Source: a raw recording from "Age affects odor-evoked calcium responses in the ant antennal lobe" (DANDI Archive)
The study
The authors image calcium in the antennal lobe of living clonal raider ants (Ooceraea biroi) and ask whether odour coding differs between young, nurse-like ants (about two weeks old) and older, forager-like ants (about two months old). Ants received five general odorants, two alarm pheromones or paraffin oil solvent, with odours at 3% or 48%.

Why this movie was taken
It is one recording of many, not chosen for its content: a 61-day-old worker given 3% 4-methyl-3-heptanone (alarm pheromone), triggered from 2.4 to 7.4 s. GCaMP6s in Orco-positive olfactory sensory neurons reports calcium in their axons in the glomeruli. Two-photon, right antennal lobe; up is lateral, right anterior, though the picture may be rotated or mirrored. Top row: mean of 4 planes 25-70 µm deep; bottom: 4 planes 85-130 µm deep. Left: fluorescence, contrast set per row. Right: change (dF/F) from the first 3 volumes; dark grey none, brighter a rise, black a fall. 40 volumes, 1.21 s apart, 0-47.18 s; 0.385 µm per pixel. Only 8 of 33 planes are used, so some glomeruli are missed. Planes are aligned in x and y only; depth shifts can cause flicker or mottling, and bleaching can cause slow dimming.

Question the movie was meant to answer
Does calcium in the antennal lobe change around the odour delivery, and if so where, when and for how long?

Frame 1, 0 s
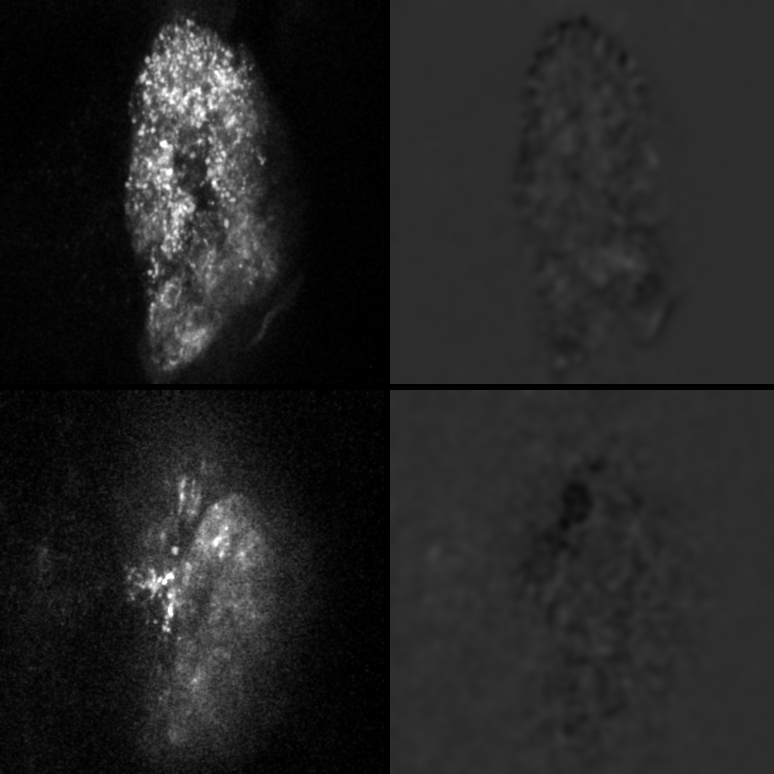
Olfactory sensory neurons send axons from the antenna into the antennal lobe, where axons carrying the same receptor generally converge on one glomerulus and synapse onto projection neurons and local neurons. Orco is the co-receptor that odorant receptors need to form ion channels. When an odour opens these channels the neurons fire, calcium enters their terminals, and GCaMP6s brightens, so the recording shows the lobe's sensory input rather than its output. Clonal raider ants have roughly 500 glomeruli, and earlier work in this species found that alarm pheromones activate only a few. This trial asks whether a low dose of 4-methyl-3-heptanone does so in an old, forager-age worker.

The odour has not yet been triggered, so the lobe is at rest. Resting GCaMP fluorescence outlines densely packed, granular terminals around a dim core in the superficial planes, and a rounded glomerular region beside bright streaks, probably axon bundles, deeper down. The superficial neuropil sits near baseline. One deep patch, lying over the most lateral of those streaks, reads about 10% below its reference. Because the third reference volume starts at about odour onset, calcium there may rise by then; spontaneous activity or a depth shift could also explain it.

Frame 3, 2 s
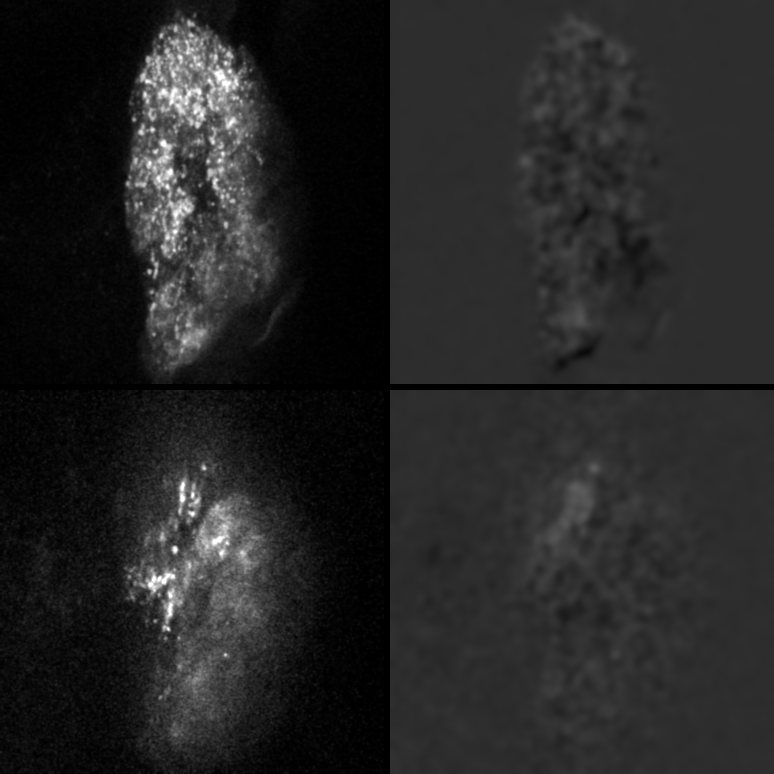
The axons in the deep lateral patch, which covers the lateral bright streaks, now carry more GCaMP6s signal. The patch was about 10% below its reference in the first volume and 6% below in the second, and is now 16% above it, a step of roughly 30% over the two resting volumes. This volume begins as the odour is triggered, so an early calcium rise in pheromone-sensitive axons fits, especially if the deep planes were scanned later in the volume. The streaks also look crisper, and the medial margin of the superficial lobe flips from brighter to darker than reference, so some depth shift accompanies the step. Movement alone is a weaker explanation, because in a second 4-methyl-3-heptanone trial of the same ant these axons step up by the same amount in the same volume, and in a trial with isopropanol they do not.

Because this volume is part of the reference, the patch's earlier dip probably reflects this later brightening rather than a separate inhibition. The rest of the neuropil shows only fine mottling, with no broad recruitment of glomeruli. If the patch is responding to odour, it should stay raised or grow in the coming volumes.

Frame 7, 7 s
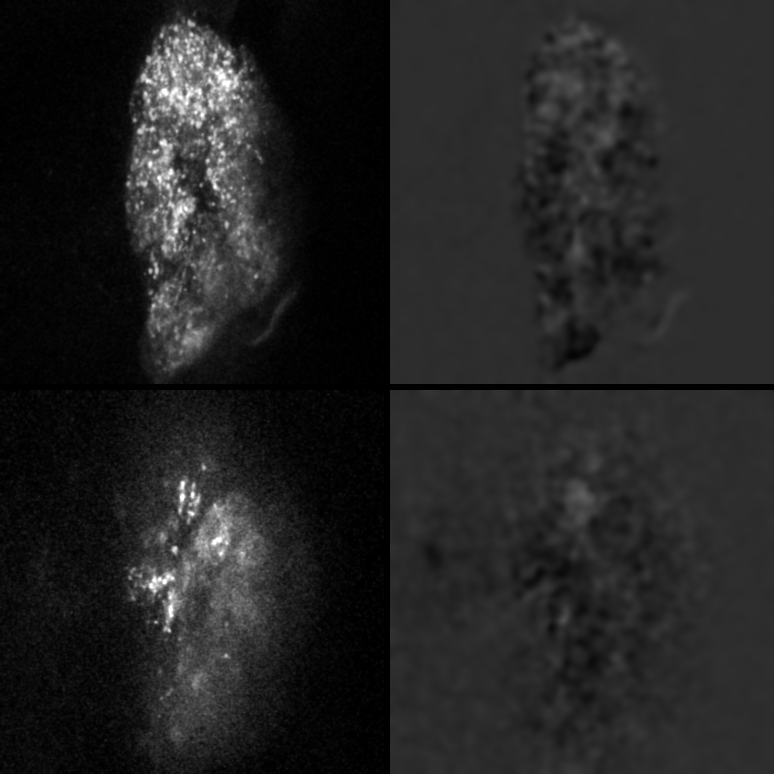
Calcium stays raised in one compact group of deep, lateral sensory axons during odour delivery. The patch, about 17 by 10 µm, weakens slightly just after onset, strengthens over the next two volumes to its peak near 6 s, about 35-40% above the two resting volumes, then partly fades by 7 s, shortly before the odour is due to stop. Its persistence supports a focal response to 4-methyl-3-heptanone, probably in one glomerulus or the axons entering it, and the same axons peak near 5 s in a repeat trial of this ant but not with isopropanol. Fading during the pulse could reflect receptor adaptation or presynaptic inhibition, but one volume cannot separate these from movement.

The patch overlaps bright streaks, so a small depth shift could still change its size. A bright punctum just lateral rises and falls with it, and the superficial medial margin stays dark. The lateral end of the superficial lobe brightens by about 10% at 5-6 s, mainly as a diffuse rim, and eases by 7 s; a similar lateral rise with isopropanol makes movement or an odour-independent effect likelier there. No other glomerulus-like region rises as strongly or as steadily, so recruitment looks sparse. A return to baseline after odour offset would strengthen the case.

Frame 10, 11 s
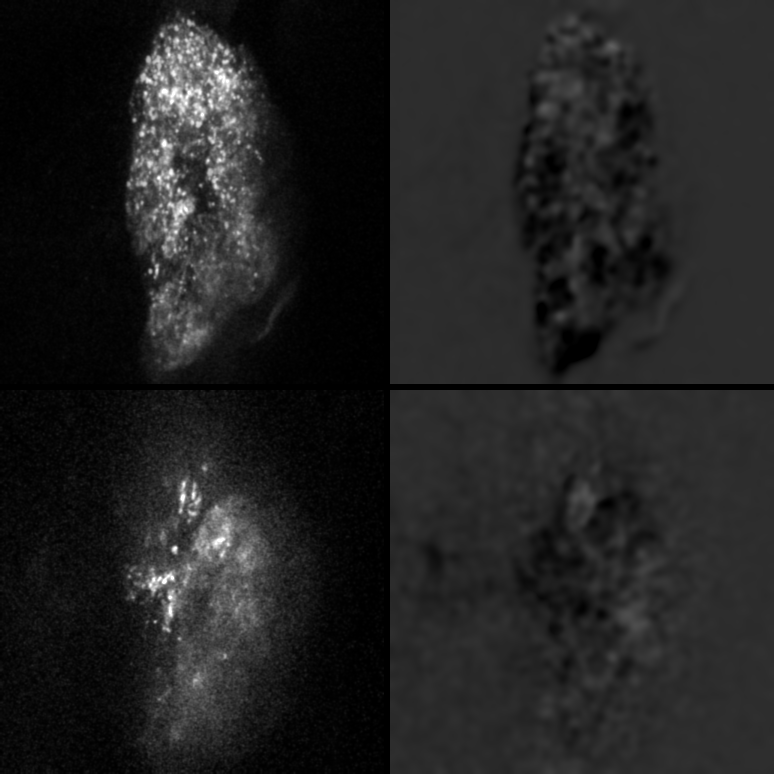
Calcium in the deep lateral axons outlasts the odour command and then begins to subside. Their patch brightens again at about 8 s, just after the valve was due to close, then weakens over the next two volumes but stays above baseline at 11 s. That rebound weakens my suggestion that adaptation or presynaptic inhibition caused the dip at 7 s; movement or noise now seems likelier. The slow fall could reflect pheromone lingering at the antenna, continued firing and slow GCaMP6s decay, which this movie cannot separate.

A second, fainter patch stands out in the deep anterior neuropil at about 10 s, roughly 14% above reference, and is already weaker by 11 s. The same area was only weakly raised from 4 to 6 s and fell back at 7 s, so its signal flickers rather than following the odour. The superficial medial margin and lobe edges darken further and the lateral patch gains a dark rim, so tissue shift is probably contributing to both patches. Recruitment still looks sparse.

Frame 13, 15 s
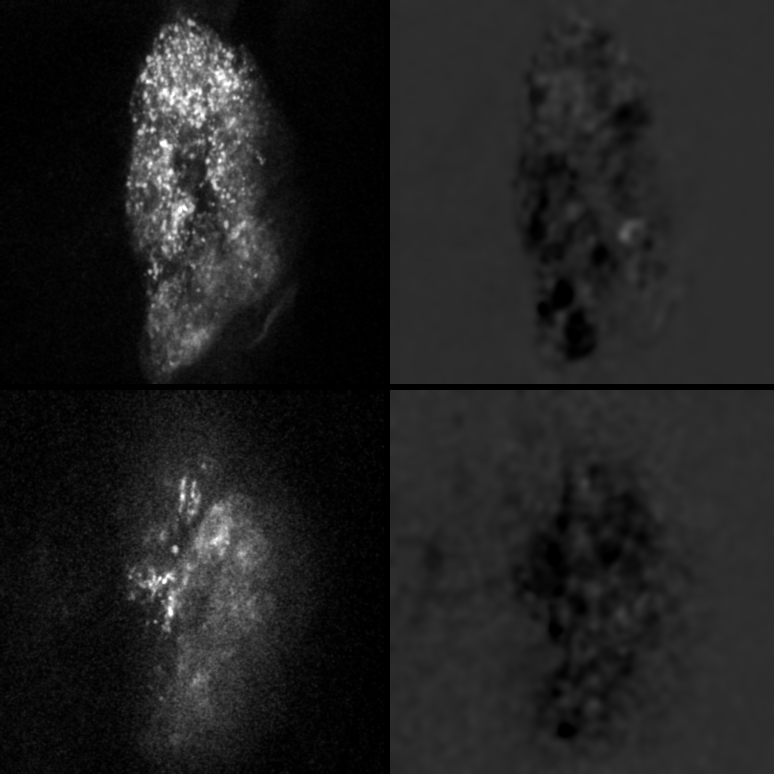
Calcium in the deep lateral axons returns to about its reference level roughly 6-7 s after the odour command ends. Their patch shrinks and weakens at 12 and 13 s, and by 15 s only a faint speck remains, although the axon bundles themselves are still visible. This is the return I was looking for, and it modestly strengthens the case for a focal pheromone response. GCaMP6s usually decays within a few seconds, so lingering odour or continued firing probably prolonged the signal.

The second, deep anterior patch has broken into small flecks, so it was probably not a sustained response. Much of the deep neuropil now sits below reference, which fits bleaching or a depth shift, though reduced resting activity is possible; the same decline may make the lateral patch appear to recover sooner.

In the superficial anterior neuropil, a small spot brightens only at 15 s as the dark area around it lifts and its texture changes, so tissue shift is likelier than delayed odour input.

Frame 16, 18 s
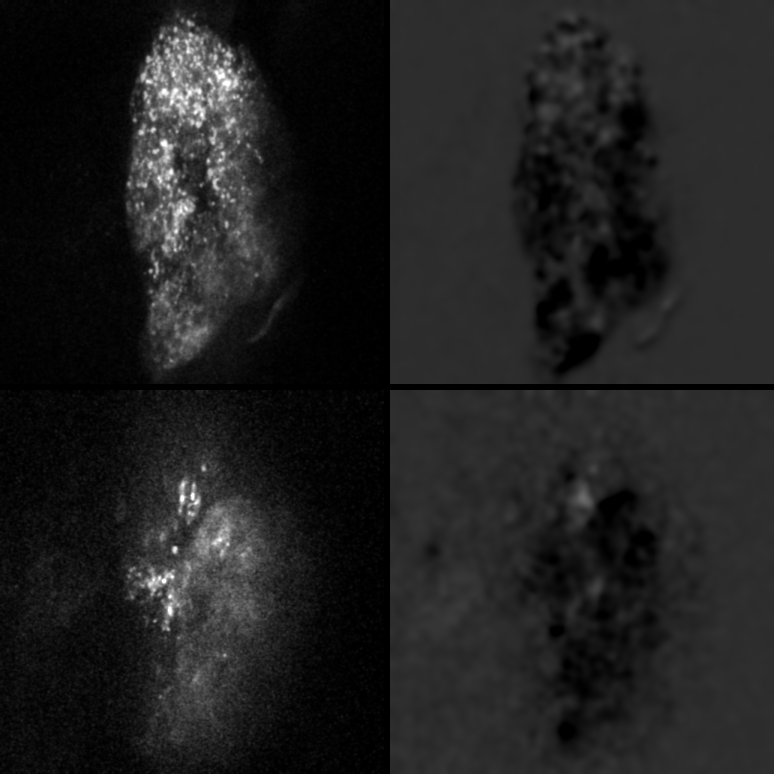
The deep lateral axons brighten again about 8-9 s after the odour command ended, so this signal is no longer a single rise and fall tied to the pulse. Their patch jumps from near its resting level to about a quarter above it at 16 s, roughly half to two-thirds of the odour peak, and stays raised through 17 and 18 s. The axon bundles look brighter in raw fluorescence, while a dark crescent appears at the edge of the adjoining glomerular region and a thin strand outside the superficial lobe brightens. These paired changes show that the tissue moved, which may have brought more of these bright axons into the imaged planes.

Movement is not the only good explanation. In a second trial of this ant with the same pheromone, these axons also rise again at about 13-19 s, and with isopropanol they do not. Renewed firing after the pheromone, or pheromone lingering at the antenna, is therefore at least as likely. The superficial anterior spot vanishes by 16 s, and its surroundings are well below reference by 18 s, which fits movement rather than delayed odour input.

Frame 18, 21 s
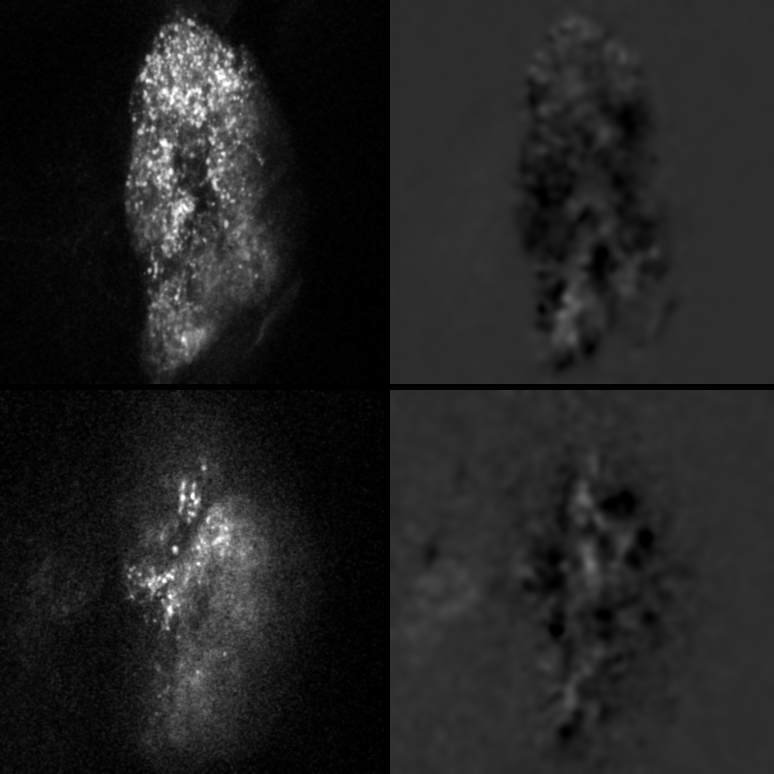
The sensory axons now brighten in several places at once, about 12-13 s after the odour command ended, which fits the lobe moving in depth better than new pheromone input. The deep lateral patch strengthens to 19 s, then weakens and narrows by 21 s. Meanwhile, a granular band comes into view between the posterior axon cluster and the rounded glomerular region, and streaks along it rise above reference. Superficially, the medial neuropil climbs from well below reference to above it within two volumes, while the strand outside the lobe brightens, then fades.

Because axon terminals, neuropil and this outside strand change together, different tissue is probably entering the imaged planes. Spontaneous firing in some axons remains possible. The rapid recovery in the medial neuropil and parts of the deep lobe also weakens bleaching, which I offered at 15 s, as the main cause of the deep decline, since bleached GCaMP6s would not recover this way.

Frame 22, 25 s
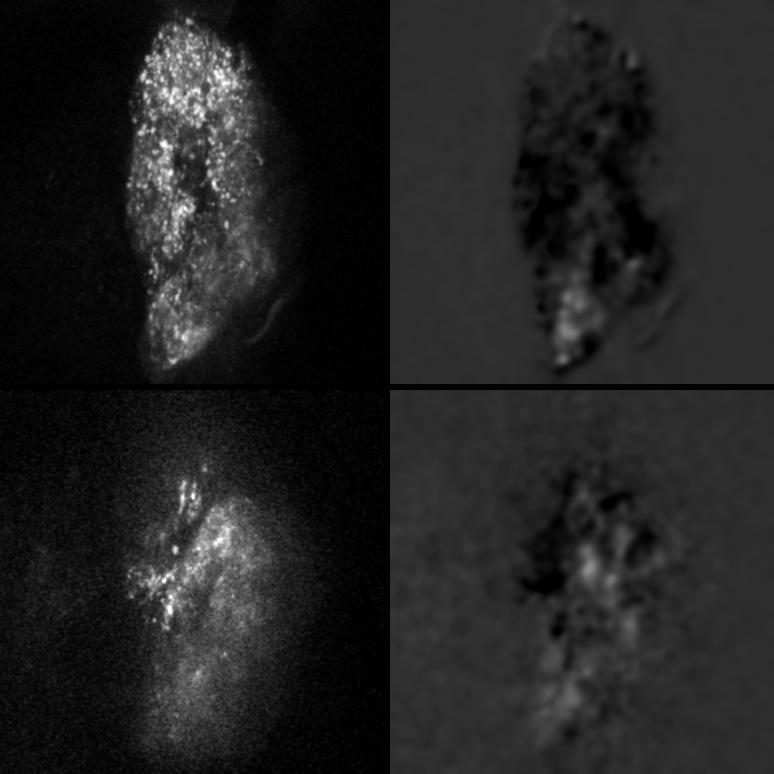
The deep lateral axons fall back close to reference, about 18 s after the odour command ended, while neighbouring axons and neuropil change in opposite directions. Their patch thins to a streak by 23 s and is barely raised at 25 s, although the bundles remain visible in raw fluorescence. The granular band beside the rounded glomerular region stays raised and strengthens slightly at 24-25 s, as the posterior axon cluster drops further below reference.

The medial neuropil rises gradually in the superficial planes and, from about 23 s, directly beneath it in the deep planes. Most of the remaining superficial lobe darkens, including its lateral tip by 25 s. This medial gain against loss elsewhere probably reflects a slow tilt or drift of the lobe, with some bleaching possible. Spontaneous calcium in medial axons cannot be excluded, but a rise this late and diffuse is unlikely to be pheromone input. The band's persistence over several volumes suggests a lasting displacement rather than brief jitter.

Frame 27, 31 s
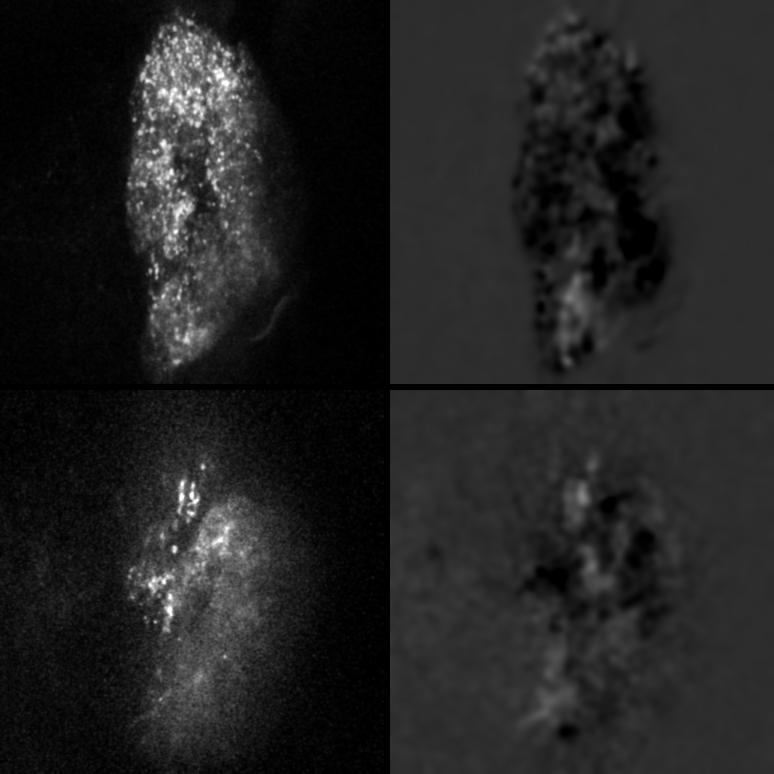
The deep lateral axons brighten abruptly at 31 s, about 24 s after the odour command ended, too late to be a simple response to the pulse. Their patch stays near reference through 30 s, then rises by about 16% within one volume as the bundles sharpen in raw fluorescence. In that same volume the superficial anterior neuropil drops far below reference, the granular band dims, and a fine fibre-like streak appears in the deep medial neuropil, so the lobe certainly moved. A burst in the lateral axons would not explain all of these changes, but it could coincide with them.

A superficial anterior spot brightens by about 30% at 28 and 30 s but much less at 29 s and not at 31 s. In the two bright volumes the strand outside the lobe slides roughly 1 µm toward the lobe, and in the dim ones it slides back, so small repeated shifts probably carry brighter tissue into that place. The lateral patch does not follow this sideways movement, so the two signals need not share a cause. The medial superficial neuropil stays raised throughout. The band's fading shows that the displacement I called lasting at 25 s is at least partly reversible.

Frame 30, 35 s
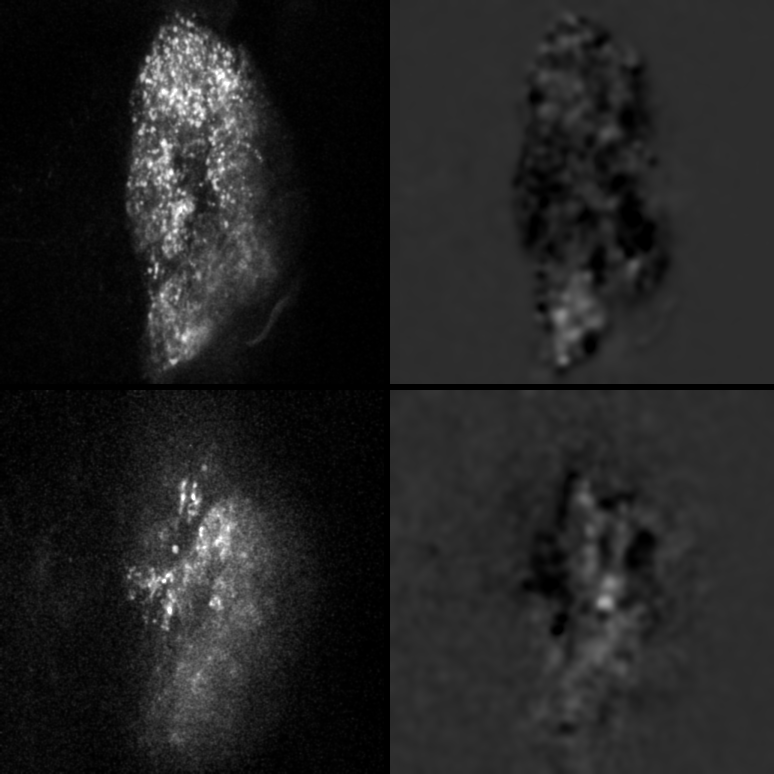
The deep lateral axons fade again over about 4 s, while a compact group of terminals just medial to the rounded glomerular region brightens, about 26-28 s after the odour command ended. The lateral patch narrows to a streak with a dark posterior rim, although its bundles remain visible. The medial spot strengthens to almost 40% above reference by 35 s, when bright puncta are visible in raw fluorescence where almost none stood out at 31 s. Spontaneous calcium in one glomerulus could produce such a spot, but the fibre in the deep medial neuropil disappears over the same interval, so different tissue entering the planes is likelier.

In the superficial planes, the anterior spot returns at 33-34 s, when the strand outside the lobe again slides toward it, and weakens at 35 s as the strand moves back. This repeated coupling strengthens the case for recurring tissue movement over odour-linked calcium in the spot. The medial superficial neuropil stays raised, consistent with the slower drift proposed earlier.

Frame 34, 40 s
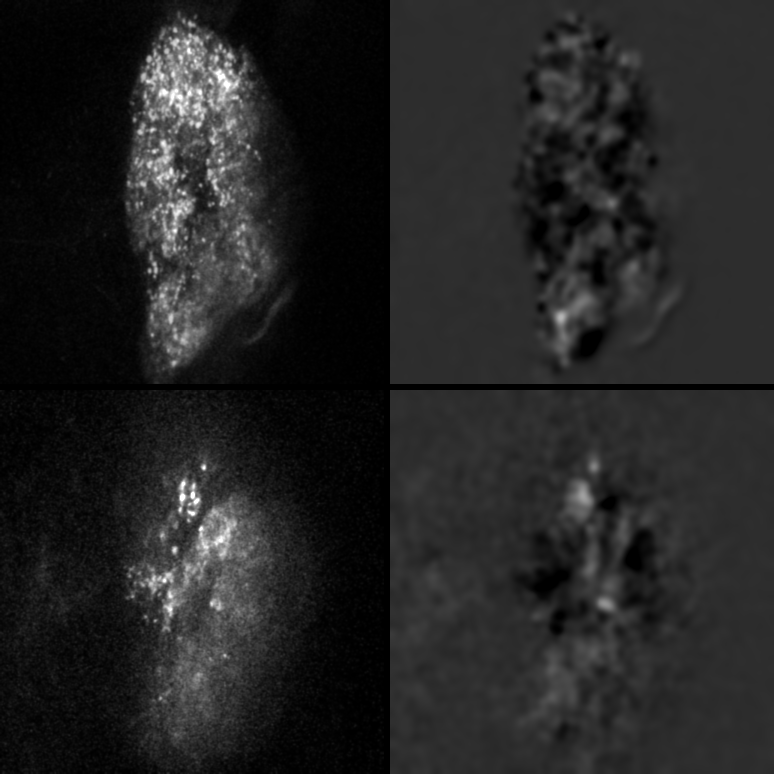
The deep lateral axons brighten for a fourth time, about 29-33 s after the odour command ended, without new pheromone to drive them. Their patch builds over three volumes to about 30% above reference at 39 s, more than during the odour, and eases slightly by 40 s, with the punctum just lateral joining in from 38 s, as it did during the odour. In raw fluorescence the same puncta brighten in place within the bundles, as expected of calcium rising in axons that stay in view, although a small depth change that brings them into better focus would look similar. Bursts of firing and tissue movement therefore both remain possible.

The superficial anterior spot returns at 39 s, when the strand outside the lobe slides toward it, and weakens slightly at 40 s as the strand brightens and slides back, so movement still explains the spot best. Because patch and punctum can rise together without odour, their pairing near 6 s is not specific evidence for a pheromone response. The medial terminals stay bright but weaken slightly, on a different course from the lateral axons; a lasting shift there is likelier than one spontaneous burst.

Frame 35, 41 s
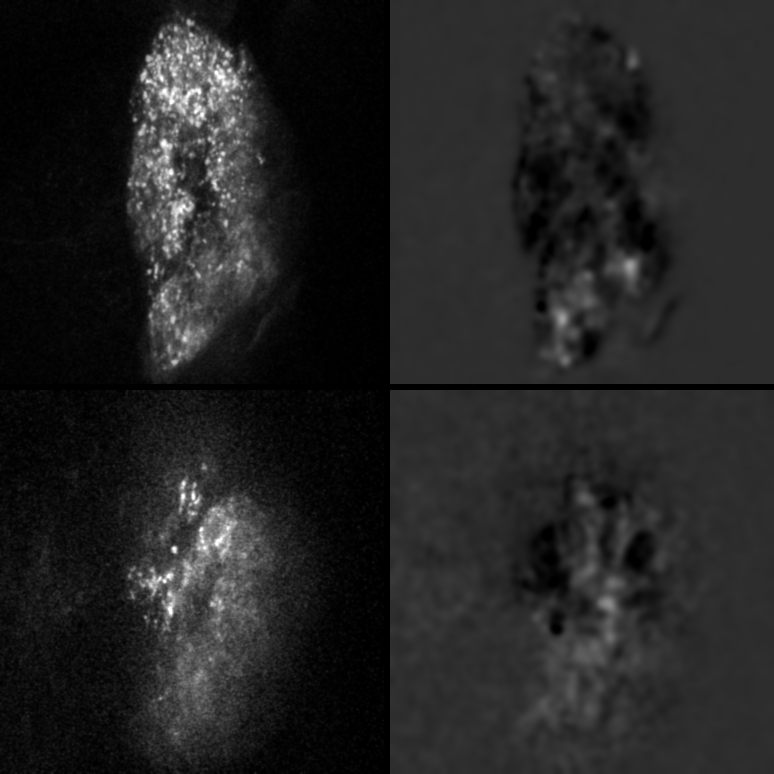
The deep lateral axons lose most of their fourth brightening within one volume, about 34 s after the odour command ended. Measured against the resting volumes, their signal falls from about 37% to 11% in 1.2 s, a half-time near 0.7 s. Calcium clearance could contribute to a fall at this rate, so it does not by itself show that the axons left the imaged planes. Their bundles stay in place while the bright puncta dim and the streaks look more parallel again, and the lateral punctum fades with the patch. The strand outside the lobe also slides back toward the lobe in this volume, so movement and a burst that ends both remain possible.

The superficial anterior spot becomes brighter and more compact, about 40% above reference, as the strand slides toward the lobe. This is the pairing seen at 33-34 and 39 s, so different tissue entering the planes is still the likelier cause of the spot than calcium in one glomerulus; a pheromone response this late is unlikely. The deep medial terminals stay raised at about the same level, as the slower medial gain persists.

